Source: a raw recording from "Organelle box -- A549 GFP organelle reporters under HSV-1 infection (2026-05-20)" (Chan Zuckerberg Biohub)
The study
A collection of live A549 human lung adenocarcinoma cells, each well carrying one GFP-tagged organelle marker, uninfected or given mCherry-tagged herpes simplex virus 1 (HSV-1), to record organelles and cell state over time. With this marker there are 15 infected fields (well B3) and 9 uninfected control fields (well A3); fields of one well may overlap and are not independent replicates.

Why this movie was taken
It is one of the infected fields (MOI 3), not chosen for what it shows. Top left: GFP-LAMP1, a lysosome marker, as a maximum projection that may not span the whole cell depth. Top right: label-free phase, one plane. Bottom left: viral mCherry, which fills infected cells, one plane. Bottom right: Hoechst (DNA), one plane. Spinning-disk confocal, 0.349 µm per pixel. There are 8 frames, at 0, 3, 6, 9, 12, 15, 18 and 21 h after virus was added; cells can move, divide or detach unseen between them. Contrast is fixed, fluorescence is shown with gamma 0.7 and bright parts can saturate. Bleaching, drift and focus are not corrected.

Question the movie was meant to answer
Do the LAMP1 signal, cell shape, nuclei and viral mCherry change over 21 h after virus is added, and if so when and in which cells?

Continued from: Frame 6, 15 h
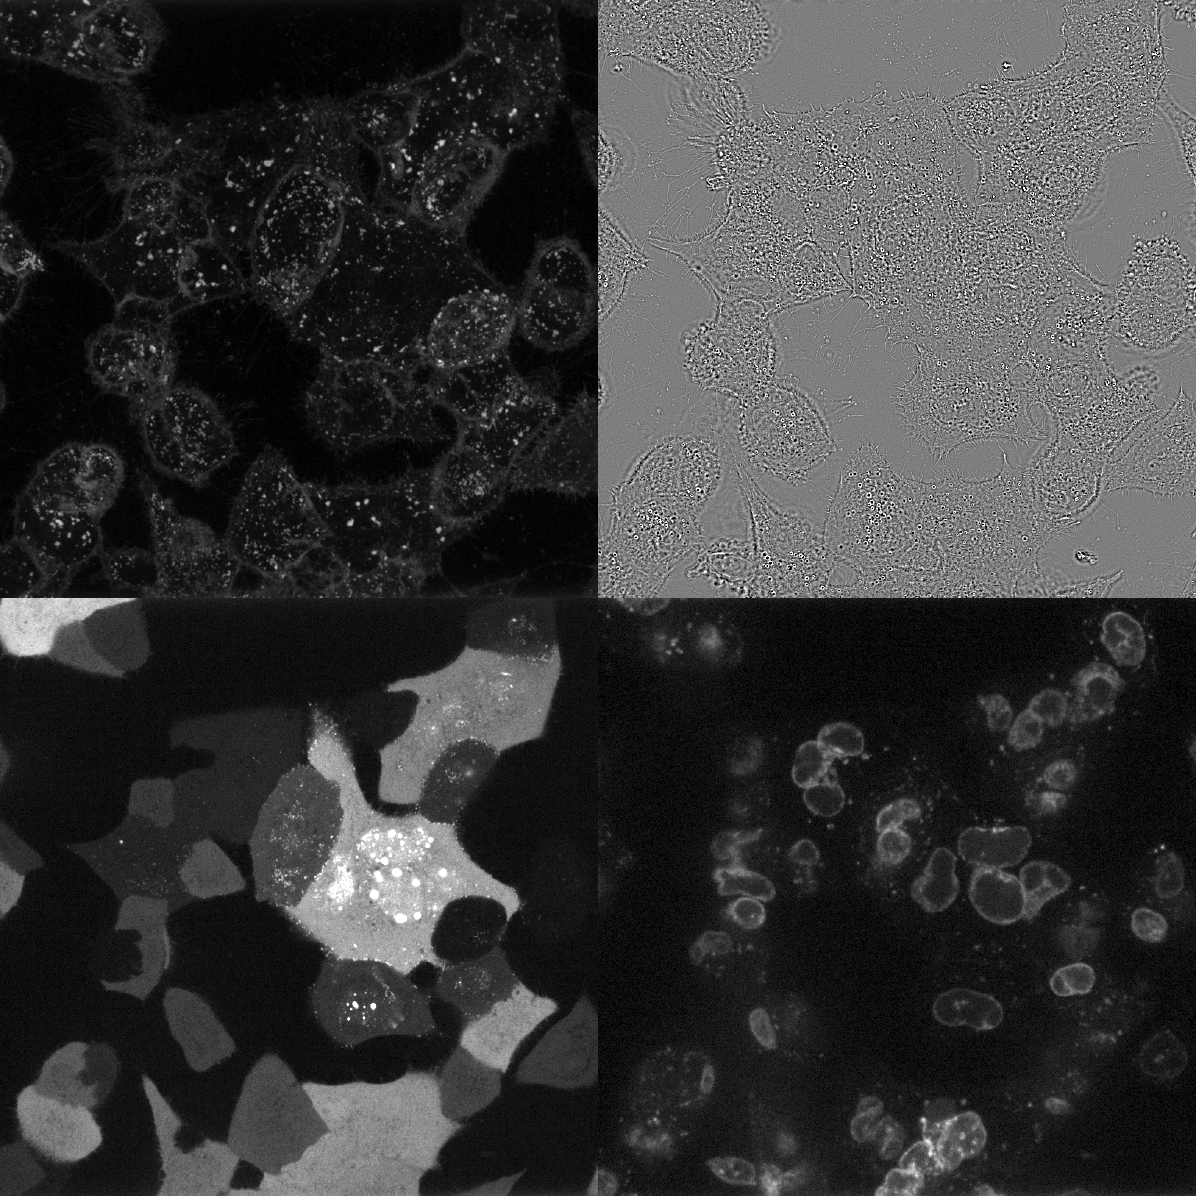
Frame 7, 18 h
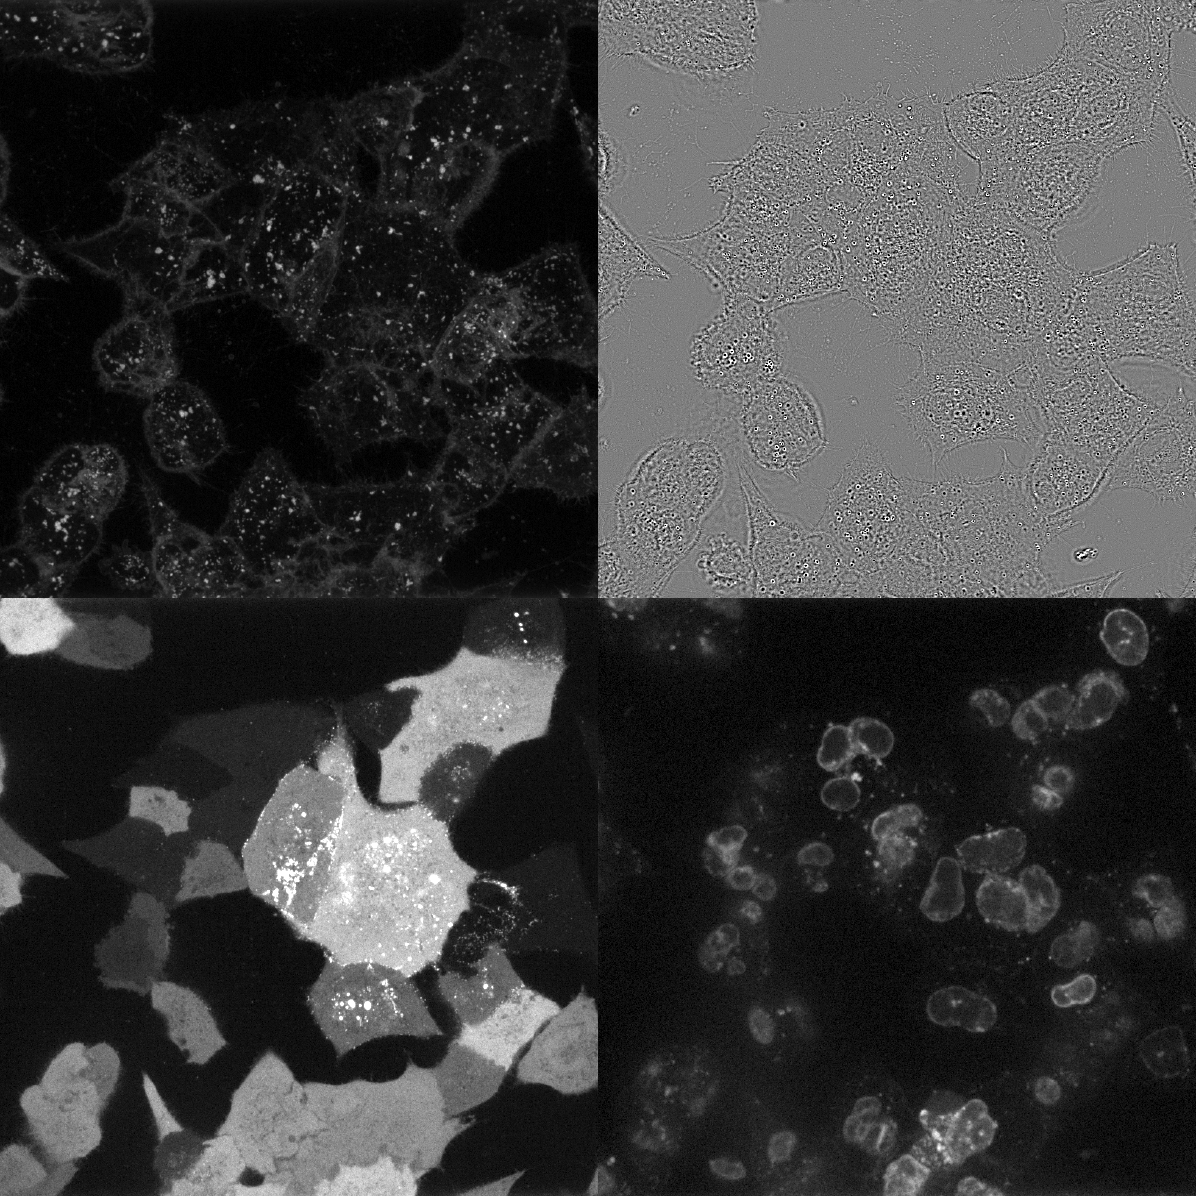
Infection has moved toward accumulation of viral product as late-starting cells catch up with earlier ones. In the lower-left pair and in two adjoining lower cells, mCherry differed sharply across the border at 15 h and is now nearly even. In both pairs the dimmer cell rose two- to three-fold while the brighter one did not fall. Mixing of cytoplasm should drain the brighter partner, so fresh expression in the dimmer cell explains this better than fusion. The large lower cell has scarcely risen since 15 h, so its accumulation has reached a plateau.

The central territory's large mCherry foci over nuclei are fewer and smaller, while smaller puncta are spread through the cytoplasm and along its edge, perhaps viral assemblies leaving nuclei, or a focal-plane change. Its left neighbour has built bright juxtanuclear clumps and lines the shared border with puncta. The right-hand neighbour, dotted with puncta since 12 h, now has many more, lining the contact with the territory, but still little cytoplasmic mCherry, suggesting particles from nearby producers. The uppermost right cell has gained larger foci over its nucleus.

The compact right-edge cell has spread out again, faintly mCherry-positive, so its rounding was not terminal. LAMP1 puncta remain scattered, without consistent collapse, but continue to thin out.

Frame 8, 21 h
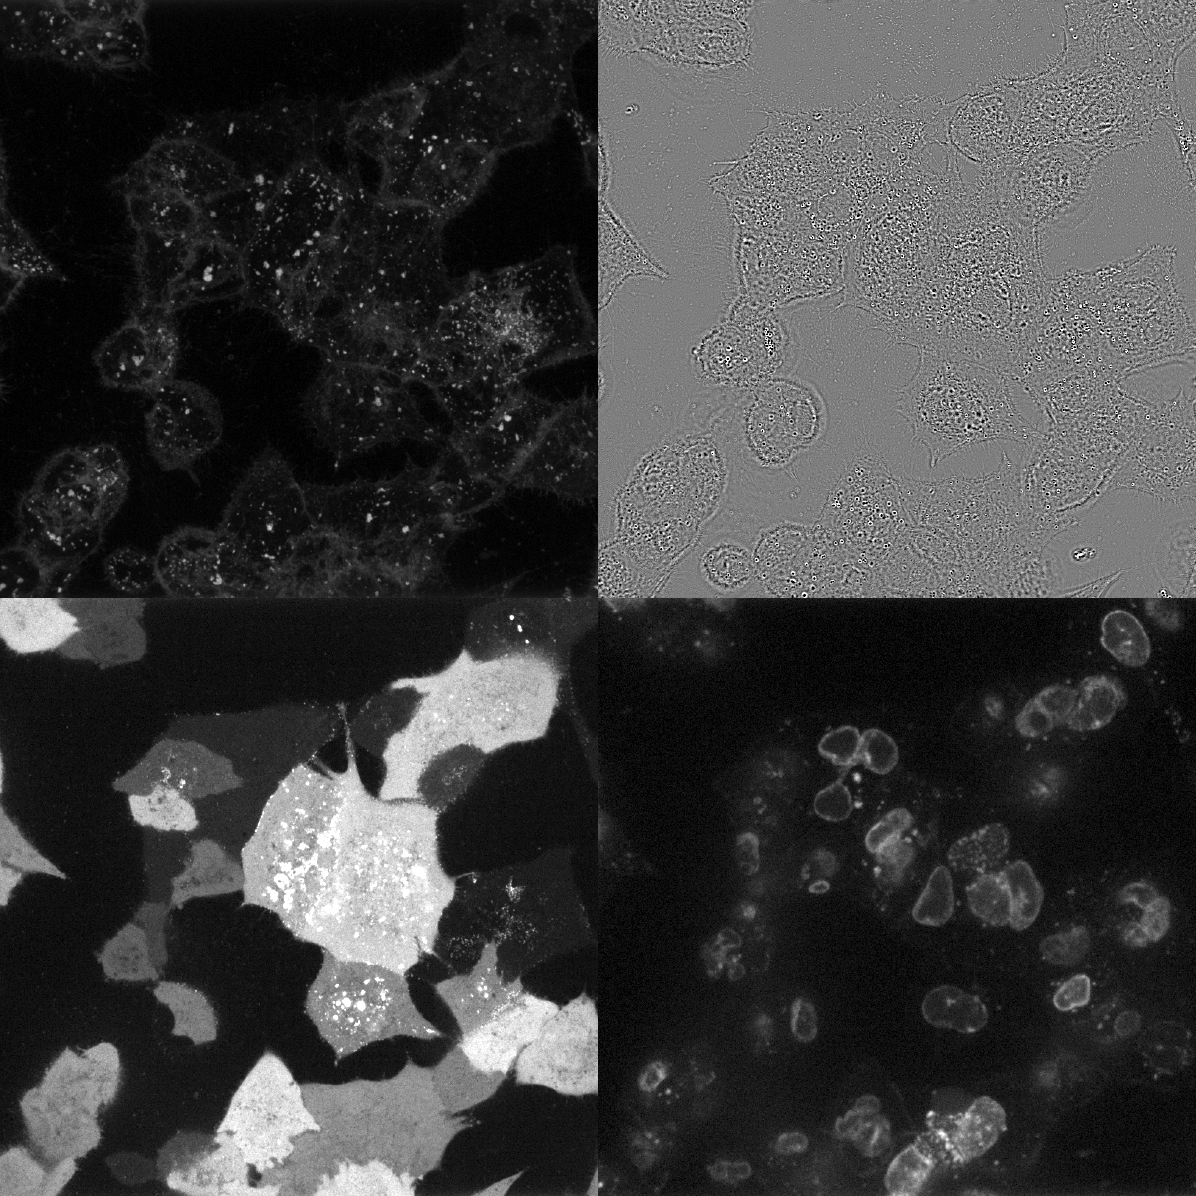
Infection is deepening in late-starting cells, while many producer cells stay attached at 21 h. The central territory's left neighbour has gained cytoplasmic mCherry and larger juxtanuclear clumps. Its border has softened but a step remains, so full cytoplasmic mixing is not shown. An upper-left cell has brightened and gained puncta.

Of the two adjoining lower cells, the late starter has nearly doubled again and is now about twice as bright as the large cell beside it, which stays on its plateau. The sharp step between them shows that each still controls its own viral output.

The right-hand neighbour still has little cytoplasmic mCherry. Puncta now gather around its contact with the spread right-edge cell, by a dense cluster of fine GFP-LAMP1 puncta, and overlap LAMP1 somewhat more often than chance alignment would give. Uptake of viral material into lysosomes is possible, but the projection cannot establish colocalisation, nor which of the two cells holds each punctum. Elsewhere LAMP1 remains dispersed but sparse, with about half as many puncta per cell area as at 0 h.

One central nucleus has changed from DNA-rimmed to speckled, perhaps late chromatin breakdown or a different plane. The upper-left cell with three hollow nuclei stays dim, so chromatin remodelling and reporter level remain uncoupled.

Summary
HSV-1 takes over A549 nuclei to transcribe its genes, copy its DNA and assemble capsids, while the host cell supplies protein synthesis and membranes. Here the sheet began nearly confluent, with dispersed GFP-LAMP1 lysosomes and textured nuclei. A small gap appeared by 3 h. By 6 h wider gaps with fibres had opened, as mCherry became barely detectable in three places. At 9 h about a dozen cells carried mCherry, several of their nuclei were hollow with DNA at the rim, consistent with replication compartments displacing host chromatin, and bare area had jumped to 11–12% of the field. By 12 h most early cells had brightened and fine puncta dotted some neighbours. By 15 h most remaining cells were positive, including two that had carried only puncta. At 18–21 h late starters caught up with or overtook earlier cells, and mCherry puncta and juxtanuclear clumps accumulated, probably viral assemblies. Many cells stayed attached at 21 h with a third of the field bare, so expression was advanced without wholesale lysis. LAMP1 puncta thinned steadily and became somewhat coarser, but never showed consistent perinuclear collapse.

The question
This movie, compared with three uninfected fields, answers most of it. Viral mCherry changes most clearly: background at 3 h, barely detectable at 6 h, patchy at 9 h, widespread by 15 h and strong in many cells at 21 h. Uninfected fields stay at background. Nuclear reorganisation is clear from 9 h and common by 12–15 h, including in a dim cell; uninfected nuclei stay textured, though irregular shapes exist there and here at 0 h. Bare area rises from under 1% to about 33% here, while uninfected fields close from about 20% to 0–2%. A second infected field opens in the same way, so retraction goes with infection, although it also affects cells without reporter and its mechanism is unresolved. LAMP1 puncta per cell area fall by about half, against roughly 5–20% in uninfected fields, and similarly in dim and bright positive cells at late times. Puncta grow slightly coarser here but smaller in controls. Bleaching alone is therefore unlikely, but cell flattening, starting density, focus and one well per condition limit the conclusion, and 3 h gaps limit cell tracking.

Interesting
1. The upper-left cell with three hollow nuclei is one of the first with detectable mCherry, at 6 h, yet rises little after 12 h and stays dim to 21 h. Viral replication may proceed there while reporter expression is restrained. The mismatch is clear, its cause uncertain. Staining ICP8, early and late viral proteins and viral DNA would test this.

2. The right-hand neighbour of the central territory carries mCherry puncta from 12 to 21 h but little cytoplasmic signal, and by 21 h a dense cluster of fine LAMP1 puncta lies at its contact with the right-edge cell. Overlap with LAMP1 is modestly above chance. It may be taking up and degrading virus from producers, or be entering infection late. Confidence is low. Fast two-colour z-stacks, blocking lysosomal acidification and neutralising antibody could separate these.

3. The large lower cell brightens until 15 h and then stays level to 21 h, while its left neighbour, six-fold dimmer at 12 h, reaches about twice its level. Early producers may stop making reporter, or balance synthesis against loss, bleaching or leak, so final brightness does not follow starting order. Confidence is high for the reversal, low for the mechanism. Frequent imaging with a membrane-integrity dye, viral transcript detection and photobleaching of one partner to test exchange would help.

